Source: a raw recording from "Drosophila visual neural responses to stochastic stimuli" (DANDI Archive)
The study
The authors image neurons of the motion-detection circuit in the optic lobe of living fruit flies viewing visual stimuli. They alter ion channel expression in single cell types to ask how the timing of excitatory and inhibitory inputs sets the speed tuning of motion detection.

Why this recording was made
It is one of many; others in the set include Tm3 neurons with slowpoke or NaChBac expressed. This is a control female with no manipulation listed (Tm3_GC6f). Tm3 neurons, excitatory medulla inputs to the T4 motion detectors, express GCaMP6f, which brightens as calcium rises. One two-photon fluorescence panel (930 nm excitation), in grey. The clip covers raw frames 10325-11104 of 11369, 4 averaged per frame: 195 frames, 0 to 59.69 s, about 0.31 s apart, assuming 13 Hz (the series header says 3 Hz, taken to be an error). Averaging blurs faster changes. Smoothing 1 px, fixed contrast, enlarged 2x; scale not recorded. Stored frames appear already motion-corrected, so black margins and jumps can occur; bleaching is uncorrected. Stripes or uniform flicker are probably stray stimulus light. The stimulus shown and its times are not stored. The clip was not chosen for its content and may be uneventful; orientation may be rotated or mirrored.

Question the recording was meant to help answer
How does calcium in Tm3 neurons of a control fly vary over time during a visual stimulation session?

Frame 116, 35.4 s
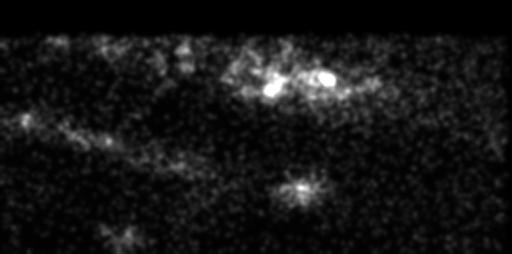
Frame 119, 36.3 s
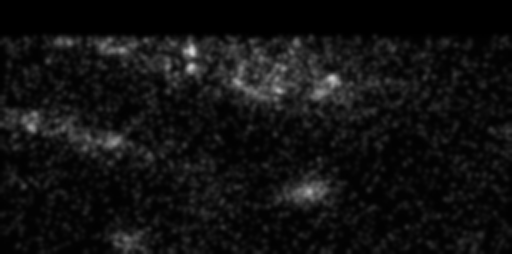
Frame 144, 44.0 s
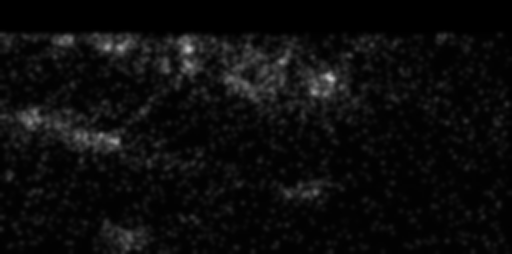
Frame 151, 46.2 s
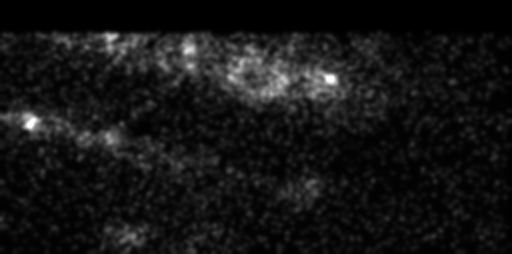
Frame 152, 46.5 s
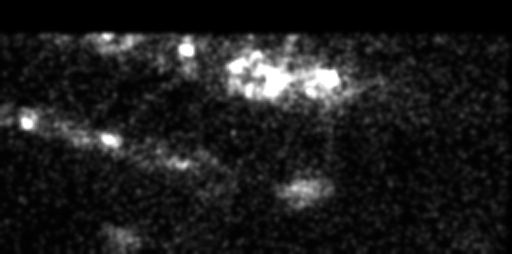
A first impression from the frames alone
Tm3 surges after the display has probably stopped are larger than any visually locked response in the clip. Seen: three abrupt rises, near 35, 46 and 53 s, clip varicosities that never reached that level during the probable stimulus blocks. No field-wide step in stray light accompanies them. Known: L1 glutamate should hold Tm3 down in darkness, so large calcium entry there is not expected from the simplest ON-pathway account. Inference: the source could be intrinsic circuit activity, a change in behavioural state, or declining tissue condition late in a long recording. A small local stimulus too weak to leak into the detector is also possible. The background explains none of these events.

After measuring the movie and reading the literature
Brief Tm3 calcium surges after display goes dark
In one control fly, motion-circuit neurons brightened strongly three times for about a second after the display had probably gone dark; the surges are real, but stray light, movement of the fly and spontaneous activity cannot be told apart.

The tests that would settle this could not be run: there is no stimulus log, photodiode trace, behaviour video or reference channel, and none of the five other movies has a comparable dark period. The cause is therefore untested, and everything below concerns three events in one fly.

Tm3 cells carry light-increment signals to T4 (established knowledge), so strong calcium entry in darkness would be surprising. For 25 s, activity comes in roughly 10 s blocks. Background then falls uniformly by about 5-7 units and its flicker shrinks, which probably marks the display stopping. After that the middle cluster is flat except for three surges at 35.1, 46.2 and 53.2 s, of 35, 61 and 69 times the dark variation. They are not noise or whole-image brightening.

The first reader's size claim is too wide. A surge beats the strongest earlier frame in 12 of 24 region-events, 13 after background subtraction. Right and deep right patch do so in 3 of 3; the deep left patch in none; the middle cluster not at 35 s. Averaging may also have flattened fast driven responses, and only 6.9% of the session was seen, so nothing can be said about the session's largest driven response.

The stray-light claim is partly right. No surge shows the display's uniform step, and at 53 s the far corner had gained 0.9 units when the middle had gained 91. But at 35 and 46 s the corner rose with calcium by 5-6 units, as much as the display step. Out-of-focus fluorescence or weak light could both do this.

I favour brief unlogged visual input to dark-adapted cells, about 50%. The events are flash-like, involve a different stretch each time, and appear nearly together in all layers. Sharp rises in other movies recur on the stimulus cycle. Against it, the image shifted by about 1.5-2 raw pixels around 3 of 3 surges (p 0.01-0.03, post hoc), so movement-linked activity keeps about 27%. At 35 s the shift follows the calcium, and a startled fly would look the same. Axial motion is unlikely because neighbouring clusters differ greatly, though horizontal alignment was imperfect at onset.

The nearest paper I opened, PMC10168698, reports brain-wide calcium rises during walking, with a similar pattern when the eyes were covered. What would remain new is Tm3 surges larger than driven responses in some regions, seen in one fly. The source paper could not be read, and ten searches finding nothing is weak evidence of novelty. This is a well-measured anomaly, most likely ordinary light responses, and needs the log and a leg camera.

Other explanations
1. Movement- or state-linked activity without visual cause, about 27%. FOR: top margin steps of +4.5, -3.0, -4.25 displayed px (about 1.5-2 raw px) within 2 frames of onset in 3 of 3; circular-shift p 0.03, random-window p 0.01. AGAINST: post hoc, n = 3, overlapping windows; shifts at frames 122, 157 and 168 had no surge of their own (122 and 157 fall in the wake of surges); at 35 s the shift follows calcium, at 46 and 53 s it starts slightly earlier. A startle to light gives the same result.
2. Spontaneous circuit events, about 11%. FOR: differing extent and frame-scale delays between regions. AGAINST: n = 3; 0.31 s averaging cannot establish propagation.
3. Declining tissue, about 7%. FOR: late in the session; surges grow. AGAINST: full recovery after each in the upper chain, no lasting elevation.
4. Axial motion or registration artefact, about 5%. FOR: displacement in 3 of 3; no reference channel. AGAINST: at 35 s left and near clusters barely change while neighbours more than double; vertical residual 0.3 px or less; slower tail in the deep patch. Horizontal residuals reached -3.9 px at the 53 s onset and 3.2 px at 35 s (quiet SD 1.0), which counts against full registration, although the elongated chains make this axis poorly constrained.
5. Detector or laser glitch, under 1%: selective, multi-frame, no duplicate frames.

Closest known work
Nearest opened: PMC10168698 (passages): adult whole-brain calcium rises with walking, with a similar global pattern when the eyes were covered with black nail polish. Same: neural activity without programmed visual input. Different: behaviour filmed, brain-wide, not Tm3 surges in the passages read. Left as new: only the cell type, the local extent and the size relative to driven responses, in one fly.
PMC13211874 (passages): Mi1, C2 and C3 GCaMP6f responses to controlled flashes; Mi1 gives a transient then a plateau and returns at light offset. Same: ON transient form. Different: not Tm3, flashes known.
PMC6823504 (one passage): imaging method, nothing relevant found.
Listings only, not opened: PMC9651947 (locomotion signals in feature neurons), PMC3012687 (intrinsic activity gating visual choice).
From memory, not found by search: pupal stimulus-independent activity; state modulation of the ON pathway.

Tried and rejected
Uniform-light test by corners and dimmest blocks: no uniform step, but weak light remains possible. Far-background subtraction: 12 becomes 13 of 24, so stray light does not create the size difference, nor extend it to all regions. Column-wise wavefront search: too coarse. Movement association: suggestive only; first registration call failed on a parameter and was rerun. Dark-epoch search in five movies: none comparable. Ten literature searches: no adult Tm3 dark surge found.
Processing: averaging 4 raw frames cannot create three multi-frame surges, but it flattens fast flicker responses and could exaggerate the size comparison. The clip holds 780 of 11369 raw frames (6.9%), so larger driven responses may exist elsewhere in the session. Display clipping lowers surge peaks. Fixed contrast cannot create the rises. Stored motion correction could add displacement but not the observed selective brightening by itself.

